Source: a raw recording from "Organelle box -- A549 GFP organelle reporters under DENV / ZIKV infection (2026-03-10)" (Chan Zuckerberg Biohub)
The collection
Live A549 human lung adenocarcinoma cells, each well carrying one GFP-tagged organelle marker, were imaged in 3D every 6 hours under Dengue virus, Zika virus or no infection (two uninfected wells), to follow organelles over time. Nobody chose this recording for what it shows; it may be uneventful.
This movie: one field of well C3, Dengue virus infection, one of 16 filmed there with this marker. Left panel: GFP-tagged ACTB, a marker for the actin cytoskeleton. Right panel: label-free phase of the same field, one plane, reconstructed from brightfield. No channel reports which cells are infected. Spinning-disk confocal, 0.353 µm per pixel. Only 4 frames, at 0, 6, 12 and 18 h after the first; filming began a few hours after virus was added, dose not given. GFP is a maximum projection that may not span the whole cell depth, reduced in size, gamma 0.7, with fixed contrast; the brightest parts can saturate. No bleaching, drift or focus correction was added. Cells can move, divide or detach unseen between frames. Fields of one well may overlap and are not independent replicates.

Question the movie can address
What, if anything, changes in GFP-ACTB signal, cell shape and cell number over 18 h in this Dengue-virus well, and does it differ from uninfected wells?

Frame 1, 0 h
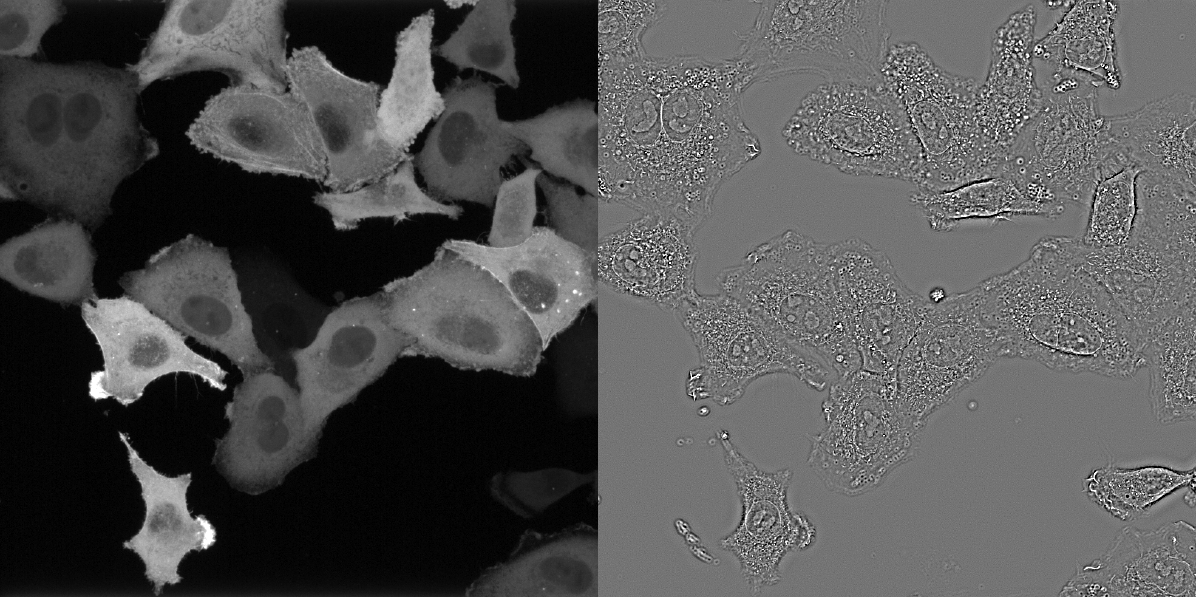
These A549 lung carcinoma cells build their cortex, protrusions and stress fibres from actin, which cycles between soluble monomers and filaments. GFP-ACTB reports both pools: the diffuse cytoplasmic glow is probably largely unassembled actin, while sharp edges mark filament-rich cortex. Nuclei mostly look darker because cells keep most actin in the cytoplasm, in other work by exportin-6 export [PMC6694222]. Dengue virus is known to enter by endocytosis and replicate on ER membranes. In one high-dose A549 study it was still multiplying exponentially at 28 h, with no obvious change in cell morphology [PMC3966871], so the experiment asks whether actin, shape or survival shifts in this early window. Nothing here identifies infected cells.

For now the population looks healthy and adherent. About two dozen cells lie spread in loose islands with open substrate between them, and phase shows intact nuclei with nucleoli and granular cytoplasm. Two strongly expressing cells carry intense actin-rich protrusions at one edge, probably ruffles, and one has thin fibres beneath its concave border, either retraction fibres or filopodia. Stress fibres are sparse. Upper-island cells already have finely beaded, GFP-ACTB-containing margins, so small surface protrusions belong to the starting state. Reporter level varies widely between neighbours, most likely expression differences rather than infection. At least two cells appear binucleate, which could reflect failed cytokinesis, common in cancer lines, and is already present at the start.

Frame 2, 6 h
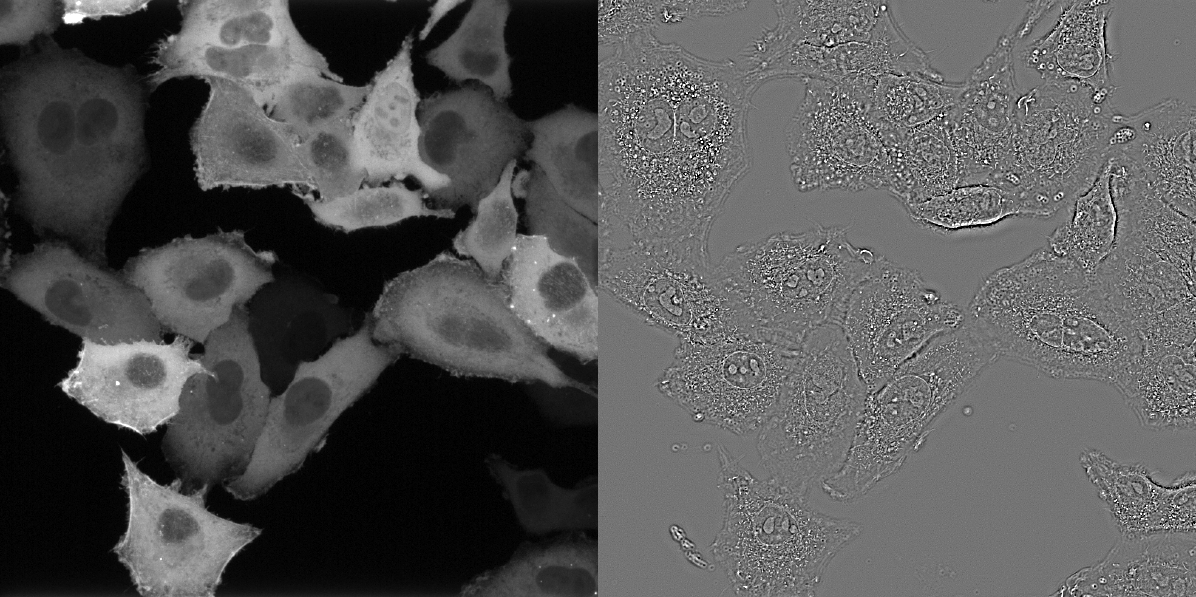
The cells are still crawling, spreading and probably dividing, so their actin machinery remains responsive. Both strongly expressing cells have lost the dense one-sided protrusions seen at 0 h. The lower one has opened from a narrow, spiky shape into a broad polygon, its footprint in view growing from roughly 630 to at least 1,000 µm², with thin GFP-ACTB-rich borders along its edges and points. This fits ruffles giving way to adhesion-anchored spreading under cortical tension, although ruffles turn over in minutes and many cycles could have passed unseen. Neighbours have moved into contact with the upper bright cell, closing gaps in the island, and another bright cell has begun to enter at the upper edge, so migration as well as division adds cells.

In the upper cluster, two smaller cells with similar reporter levels now lie where one larger cell was, probably its daughters, though no mitosis was caught. Typical GFP-ACTB level is almost unchanged, including in the large binucleate cell. The lower bright cell is modestly dimmer as it spreads, as expected if the same actin lies in a thinner layer. No clear rounding or loss of cells appears, so there is no obvious Dengue cytopathic effect yet; uninfected A549 cells of this experiment lose edge ruffles and spread in the same way over these hours.

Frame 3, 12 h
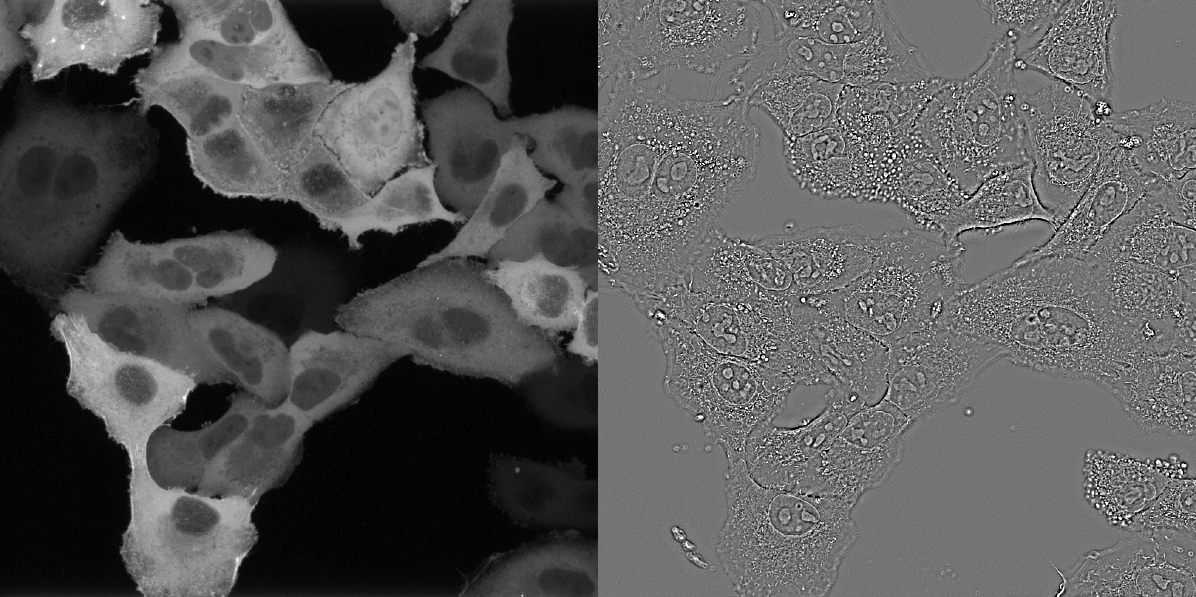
The population is still growing and knitting together, with no sign of actin collapse. The two strongly expressing cells have met through a narrow, concave-sided bridge. GFP-ACTB-rich fibres run along it and fan into the upper cell's extended tip, suggesting contractile bundles under tension between adhesions, though fusion cannot be excluded. Just beside them, more cells surround a small gap than at 6 h: the elongated cell and its bilobed-nucleus neighbour have probably each divided, as pairs of similar reporter level now lie there. In the upper island, two nuclei likewise sit where one did, and at the right edge two bright cells now lie where one was. The cell that was entering at the upper edge has crawled further in.

One cell above the gap now holds two closely pressed nuclei instead of one; the larger is curved, so in places it looks like a third. It may have just divided, or have failed to separate. One dim cell at the lower right has gained round, refractile beads along its border in phase, and its GFP-ACTB margin is scalloped to match, so at least some of them are probably small blebs or protrusions of the surface. Upper-island cells, finely beaded from the start, show more of the same. Uninfected cells in this experiment can be just as heavily beaded, so the beads do not by themselves indicate Dengue.

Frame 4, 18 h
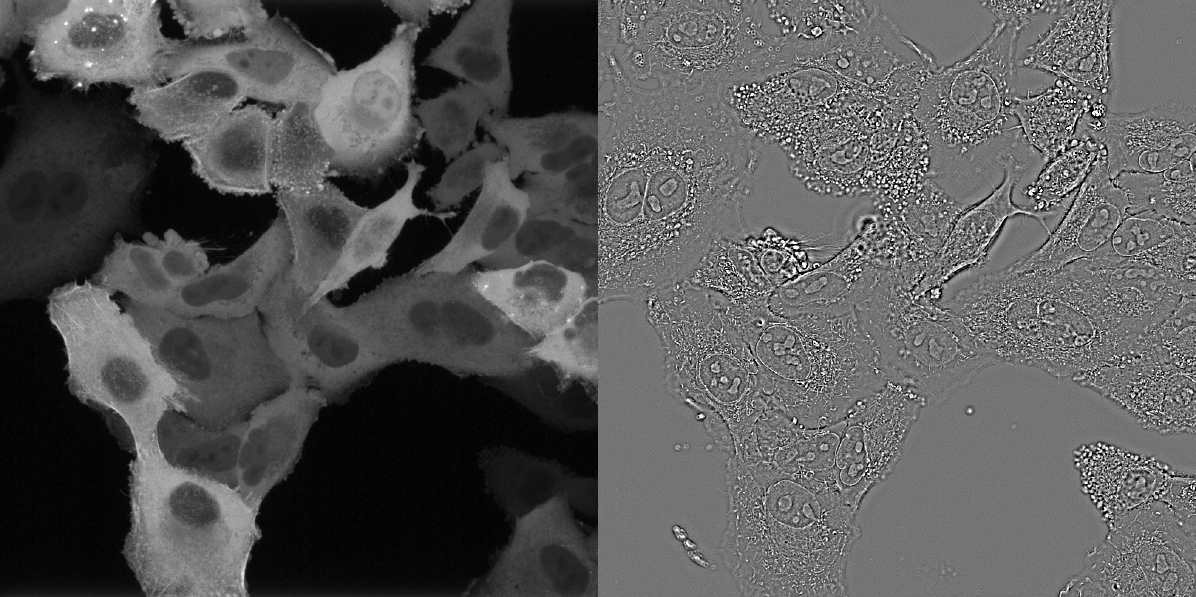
The cells are rearranging by contraction as well as spreading. The upper island has loosened, with small spaces opening between formerly packed cells. Two of its members now reach the lower group, one drawn into a spindle. GFP-ACTB stands out in straight stress fibres, along one cell-cell border and in surface puncta, perhaps microvilli or endocytic actin patches. Phase beading over these cells is now coarser. Below, spreading cells have closed the small gap, and the bright pair remains bridged.

The cell with two pressed nuclei at 12 h has contracted, trailing retraction fibres and bearing rounded blebs around one compact nucleus, where pressure probably pushes membrane off a contracted cortex. Both nuclei remain unfragmented but look smaller, so early apoptosis, reversible blebbing and blebbing daughters all fit. Its new neighbour, with a long notched nucleus, is probably the cell that lay just below at 12 h and has crawled up. At the right, two compact, beaded cells replace one larger one, probably daughters.

The dimmest cell of the lower group no longer has a matching nucleus or visible body. It may have detached, moved, or slipped under brighter neighbours; a rounded, out-of-focus refractile body near its former edge is suggestive only. The beaded lower-right cell remains attached. This scattered stress is not a population-wide actin collapse. A probable daughter pair in an uninfected well blebs too, so blebbing alone cannot be assigned to Dengue.

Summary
A549 cells shape themselves by assembling actin into cortex, protrusions and contractile fibres, and GFP-ACTB reports these filaments together with the diffuse, unassembled pool. At 0 h, about two dozen cells lay in loose islands, and two strong expressers carried dense one-sided protrusions, probably ruffles. By 6 h those protrusions were gone, and the lower of these cells had spread into a broad polygon. At 12 h the two cells had met through a narrow bridge, and pairs with similar reporter levels suggested divisions, though no mitosis was caught. By 18 h the upper island had loosened, one member had become a spindle reaching the lower group, and lower cells had closed a gap. Fibres, cell borders and surface puncta still showed organised actin. Stress stayed local: beaded margins spread in the upper island and on a lower-right cell from 12 h, a contracted cell with two nuclei bore blebs at 18 h, and one very dim cell could no longer be found. The population otherwise remained adherent, with about thirty-five cells in view.

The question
This movie, set beside one other Dengue field and four uninfected fields from two wells, answers the question partly. Cell shape changed throughout, through protrusion loss and spreading (0 to 6 h), bridging (12 h) and local contraction (18 h). Cell number rose by nearly half, although migration and field edges blur how much was division. Cell-covered area rose from 51 to 65% here and 57 to 72% in the other Dengue field, against 35-47% to 60-67% in uninfected fields, so Dengue wells kept spreading or growing. Median GFP-ACTB signal over cells fell about 12% here, within the 3 to 21% fall of uninfected fields. Beaded margins and blebbing also occur without virus. Only the other Dengue field held a fragmented cell and a heavily vacuolated one at 18 h, with nothing like them in these four uninfected fields; two cells are a hint, not an effect. No Dengue-specific actin change is therefore detected in this small sample. In other A549 work morphology was not obviously altered at 28 h [PMC3966871], and in ECV304 cells stress-fibre loss was clearest at three days [PMC2930870], so 18 h may precede overt damage. The missing infection marker and dose still limit this.

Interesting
First, the large binucleate cell keeps two nuclei without visibly dividing while its GFP-ACTB falls by about a third, nearly all after 6 h and more than the field as a whole. It may be arrested, thinning as it spreads, or making less reporter. I am confident of the dimming, not its cause. Z-summed GFP, a volume dye, cell-cycle markers and viral-antigen staining would separate these.

Second, one bright upper-island cell shows nearly as much signal over its nucleus as in its cytoplasm from the start, with nucleoli as dark spots, clearest from 6 h. This could be nuclear actin, or cytoplasm stacked above the nucleus in the projection. Some bright uninfected cells look similar, so it need not involve virus. Confidence in the cause is low; single optical sections and a nuclear-actin probe would test it.

Third, upper-island cells, already finely beaded at 0 h, gain coarser refractile granules from 12 h, and one also carries GFP-ACTB puncta at 18 h. Surface protrusions fit the beads at margins; vesicles or lipid droplets, the last increased by Dengue in BHK cells at 48 h [PMC2760139], remain possible elsewhere. The local increase is moderately clear, but bead density over the field stays near the range of uninfected fields. Membrane and lipid-droplet dyes with antigen staining, in infected and control wells, would help.

